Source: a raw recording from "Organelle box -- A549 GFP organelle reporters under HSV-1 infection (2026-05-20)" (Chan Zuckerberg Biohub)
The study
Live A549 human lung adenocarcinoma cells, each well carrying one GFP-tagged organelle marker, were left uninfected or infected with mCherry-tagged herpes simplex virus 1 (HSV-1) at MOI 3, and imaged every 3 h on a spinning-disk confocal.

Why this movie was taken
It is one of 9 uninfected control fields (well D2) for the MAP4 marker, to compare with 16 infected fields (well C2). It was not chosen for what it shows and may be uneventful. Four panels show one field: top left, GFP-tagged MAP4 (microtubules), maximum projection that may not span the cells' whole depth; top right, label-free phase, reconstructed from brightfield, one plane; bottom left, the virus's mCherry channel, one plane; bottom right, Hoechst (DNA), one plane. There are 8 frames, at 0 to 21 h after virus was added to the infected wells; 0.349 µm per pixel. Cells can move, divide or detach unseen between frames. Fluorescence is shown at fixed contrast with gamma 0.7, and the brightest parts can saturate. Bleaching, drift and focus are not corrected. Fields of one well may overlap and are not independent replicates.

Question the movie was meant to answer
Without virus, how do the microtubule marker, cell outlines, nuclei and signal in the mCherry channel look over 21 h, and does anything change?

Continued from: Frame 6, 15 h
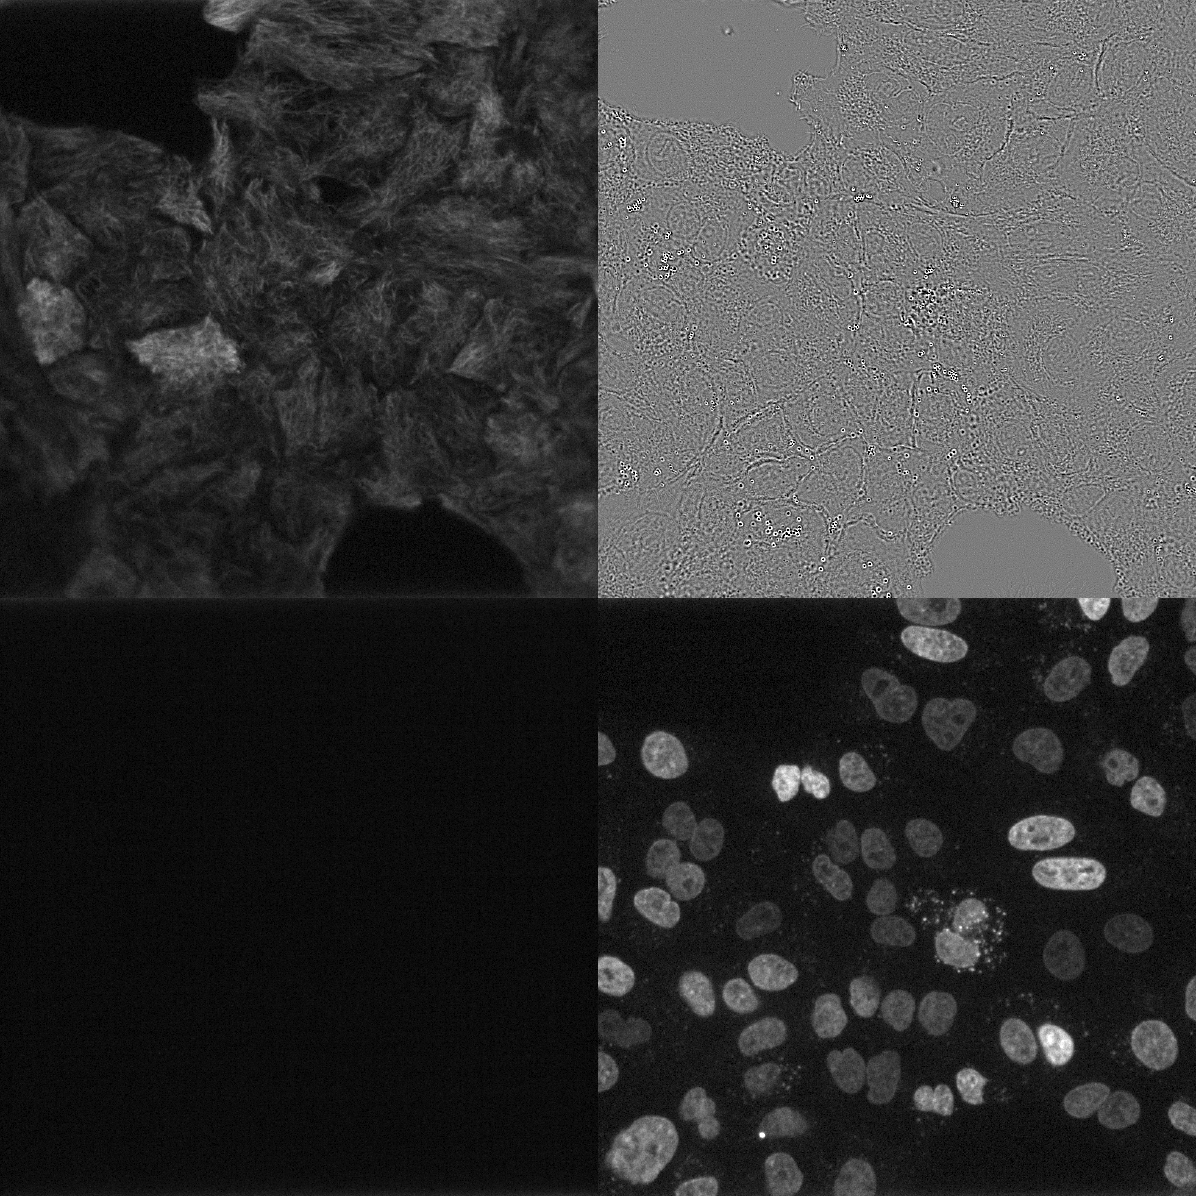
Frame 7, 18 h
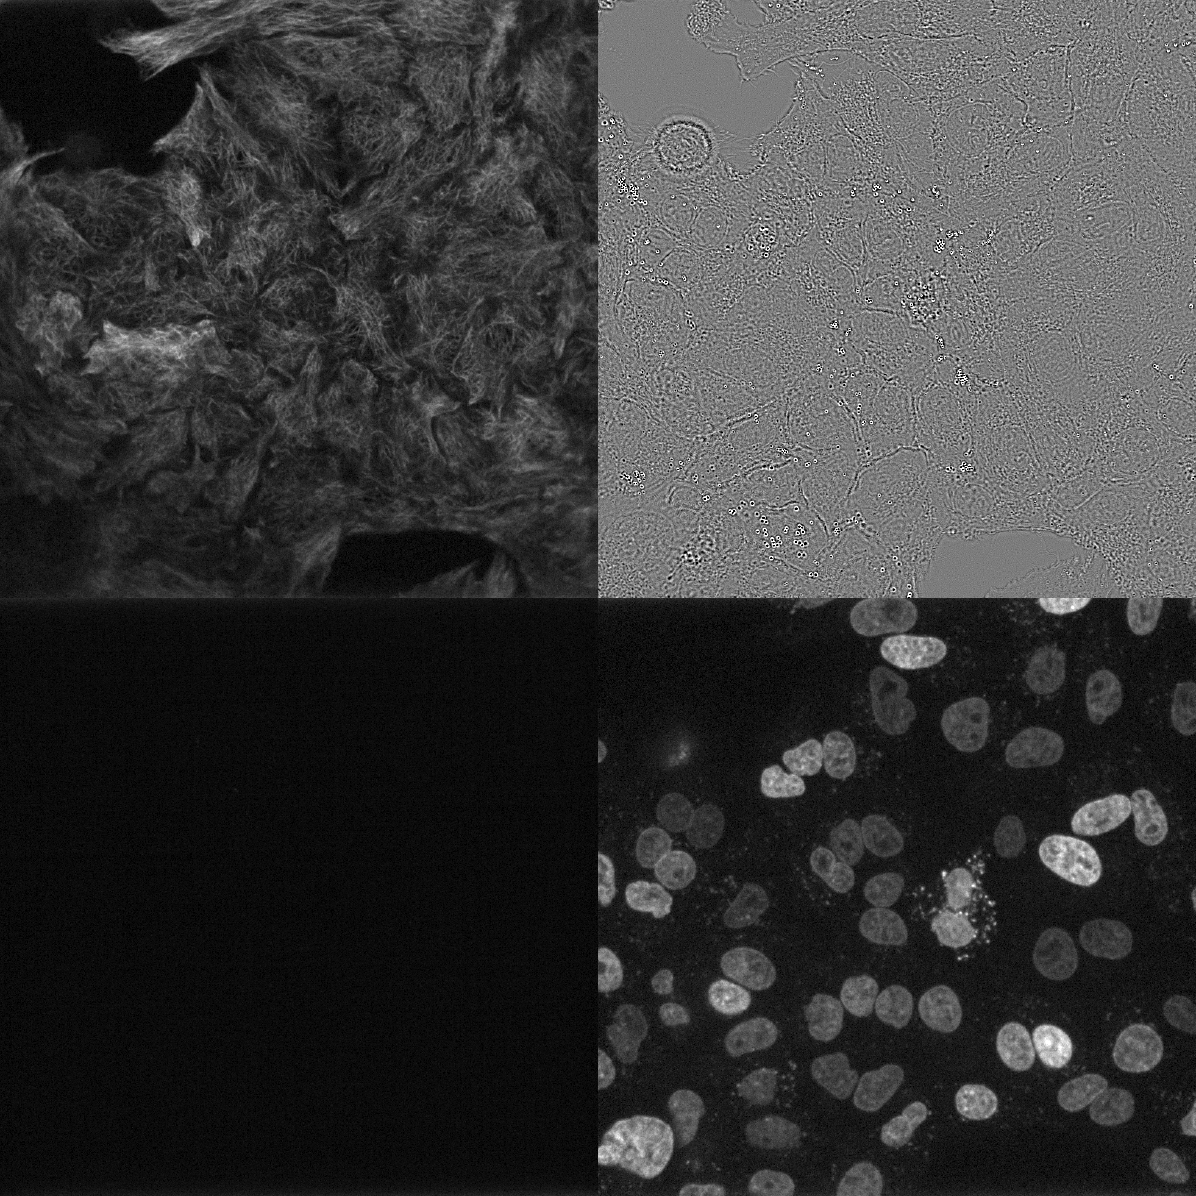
Proliferation and gap closure continue together. At the left shore of the upper gap, a cell has rounded up where a spread cell with a smooth nucleus lay at 15 h. Its MAP4 is barely visible and its Hoechst signal is blurred, as expected if the chromosomes sit above the imaged plane. Fine retraction fibres at the nearby edge make mitosis likely, but without a resolved plate a dying or detaching cell remains possible.

The compact, bright pair from 15 h is now larger, smoother and less intense, supporting early G1 decondensation. On the left, one nucleus has apparently given way to two small, dim ones, probably daughters. Beside the lower gap, one postmitotic nucleus has rounded up while another stays two-lobed.

The right island's upper lobe has pushed roughly 35 µm farther into the upper gap, its microtubules bundled along the direction of advance; cells also narrow the lower gap with a thin lamella. MAP4 is sharp again, so focus better explains the 15 h dimming than bleaching. mCherry stays at background.

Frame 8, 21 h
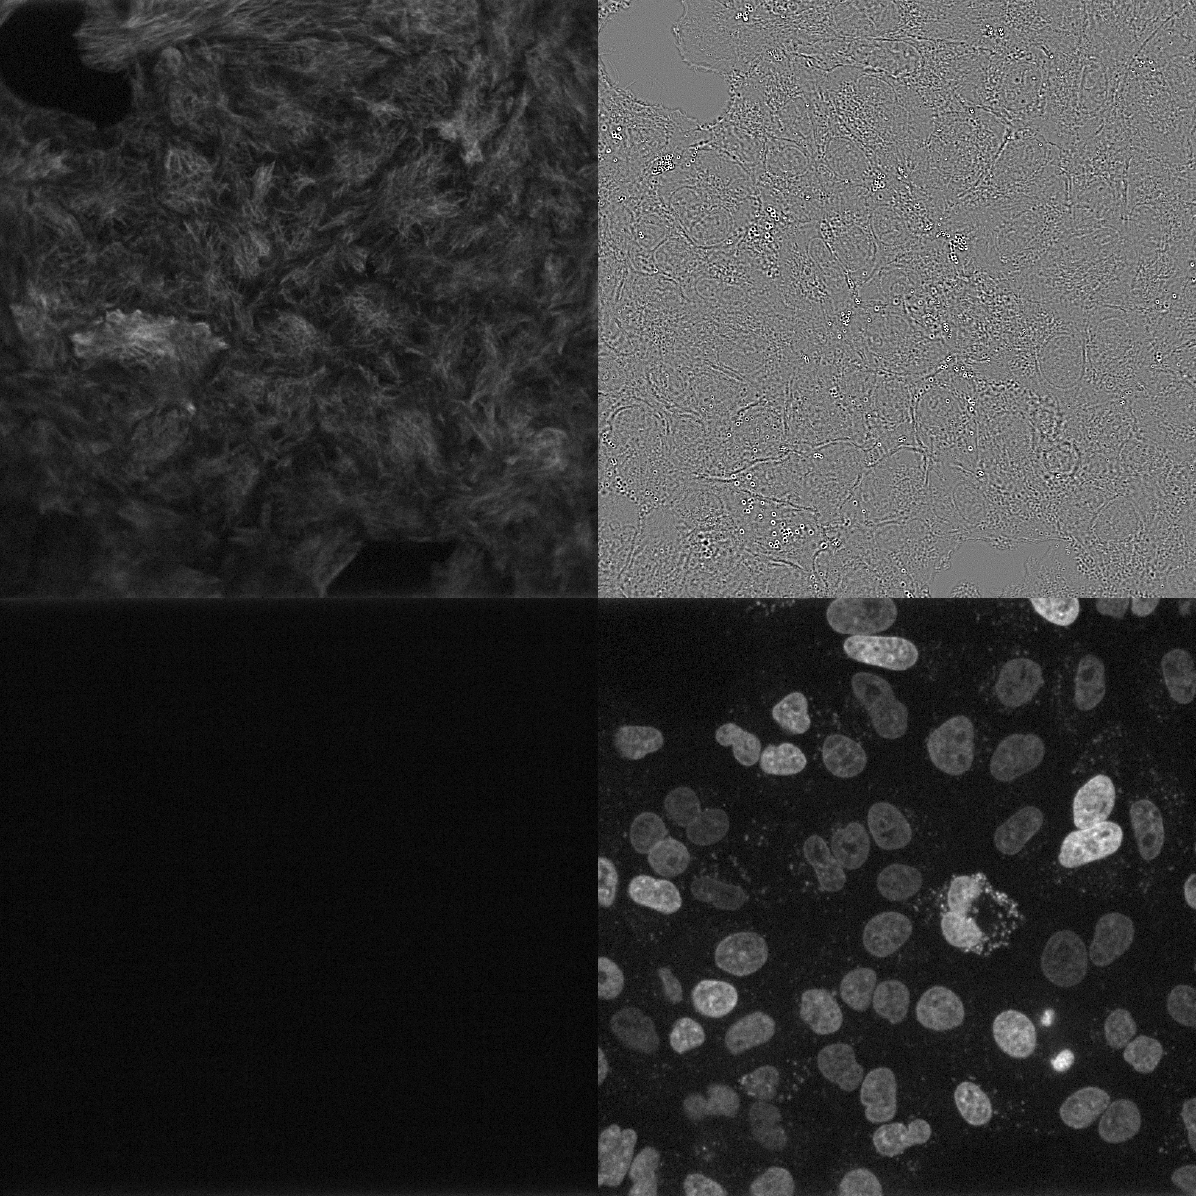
The uninfected sheet is still dividing at 21 h, and a cell above the lower gap is probably caught in late anaphase or telophase. Its bright nucleus has become two compact Hoechst masses about 16 µm apart, within rounded outlines. This nucleus can be followed back, always beside its partner, to the compact daughter pair of 0 h, so the cell has probably run from one division to the next in about 21 h; in other work, untreated A549 cultures doubled in 19 h (PMC6039982). Its sister has grown to more than twice its early area but has not divided. The masses' unequal size could reflect tilt through the single plane or uneven segregation; apoptotic fragmentation is less likely but not excluded. To their right, a large nucleus has given way to two smaller ones beneath bright MAP4, probably daughters with rebuilt microtubules.

The cell rounded up at 18 h has gone, and nuclei now flank its site within flat, MAP4-filled cytoplasm. This favours completed mitosis over death or detachment. Respreading and migration have halved the upper gap and narrowed the lower one.

The central nuclei now curve around a Hoechst-free zone ringed by specks, perhaps lysosomes surrounding another organelle. MAP4 is dimmer but filamentous, so focus or bleaching may contribute. With mCherry at background throughout, mitotic rounding, transient MAP4 redistribution and crowding are this field's virus-free baseline.

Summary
A549 cells hold together as an epithelial sheet that grows by division and spreads into free space, with MAP4-decorated microtubules filling most interphase cells. Two nearly merged islands at 0 h became one crowded sheet by 21 h. The upper gap shrank from about 8,800 to 1,100 µm², the lower one from about 2,500 to 500 µm² within the field, and nuclei in view rose from roughly 40 to about 70, through division and probably some entry from outside the field.

A cell with condensed chromatin was present at 0 h and another probable mitosis at 3 h. A metaphase cell at 6 h had rounded up on retraction fibres, and three probable mitoses followed at 12 h, a rounded cell at 18 h and a probable late anaphase or telophase at 21 h. The last arose in one nucleus of the newly divided pair seen at 0 h, so one cell apparently completed a full cycle in about 21 h. At 6 and 12 h, mitotic cells had dim MAP4 without interphase filaments, with the remainder brightest around the chromosomes in the clearest cases. By the next frame, filaments again crossed their sites, mostly beside paired, dim nuclei. This fits microtubule arrays being dismantled for the spindle and rebuilt within 3 h, although chromosome separation mostly fell between frames.

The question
Partly answered. Without virus, MAP4 stays filamentous in most spread cells wherever focus allows, and dims in rounded or mitotic ones (6, 12, 18 h). A flat left-edge cell with an outsized nucleus also stays dim from 6 to 18 h, so dim MAP4 alone does not mark mitosis. Outlines stay cohesive while edges advance. Nuclei remain mostly smooth or lobed, but become more numerous and closer together (0 versus 21 h). The mCherry channel stays at background in all eight frames, so nothing in it imitates viral signal; in one infected field the same channel is visibly raised by 6 h. Rounding, condensed chromatin and crowding therefore do not by themselves indicate infection. Sheet-wide MAP4 brightness swings between frames (3, 15 and 21 h dim) are probably mainly focus, since other control fields dim at different hours, so absolute intensity is a poor measure. One field cannot represent all controls, and 3 h sampling leaves brief events unseen.

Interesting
1. Two central nuclei stay together for 21 h without visibly dividing, with Hoechst specks beside them and a speck-ringed void at 21 h. They may share one binucleate cell with dye-loaded lysosomes around a vacuole or the cell centre; another field holds a similar bright pair with specks inside one large flat cell at 0 h. Confidence is moderate for lysosomes and low for binucleation. A membrane marker, LysoTracker and a centrosome marker would test this.

2. Some divisions may segregate chromosomes unevenly. One figure condensed at 12 h left a lobed cluster at 15 h, with a lobed nucleus still there at 21 h, and the 21 h masses are unequal. Confidence is low, because single planes mislead and many nuclei were already lobed at 0 h. H2B imaging in z every few minutes, with centromere staining, would test it, as would omitting Hoechst to check for dye or light damage.

3. A few left-island cells keep much brighter MAP4 than neighbours, from 0 h to 21 h. They may express more reporter, bundle microtubules or simply be thicker. I am confident of the difference, not its cause or each cell's identity. Tubulin and acetylated-tubulin staining, with cell-height measurement and nocodazole challenge, would separate these.

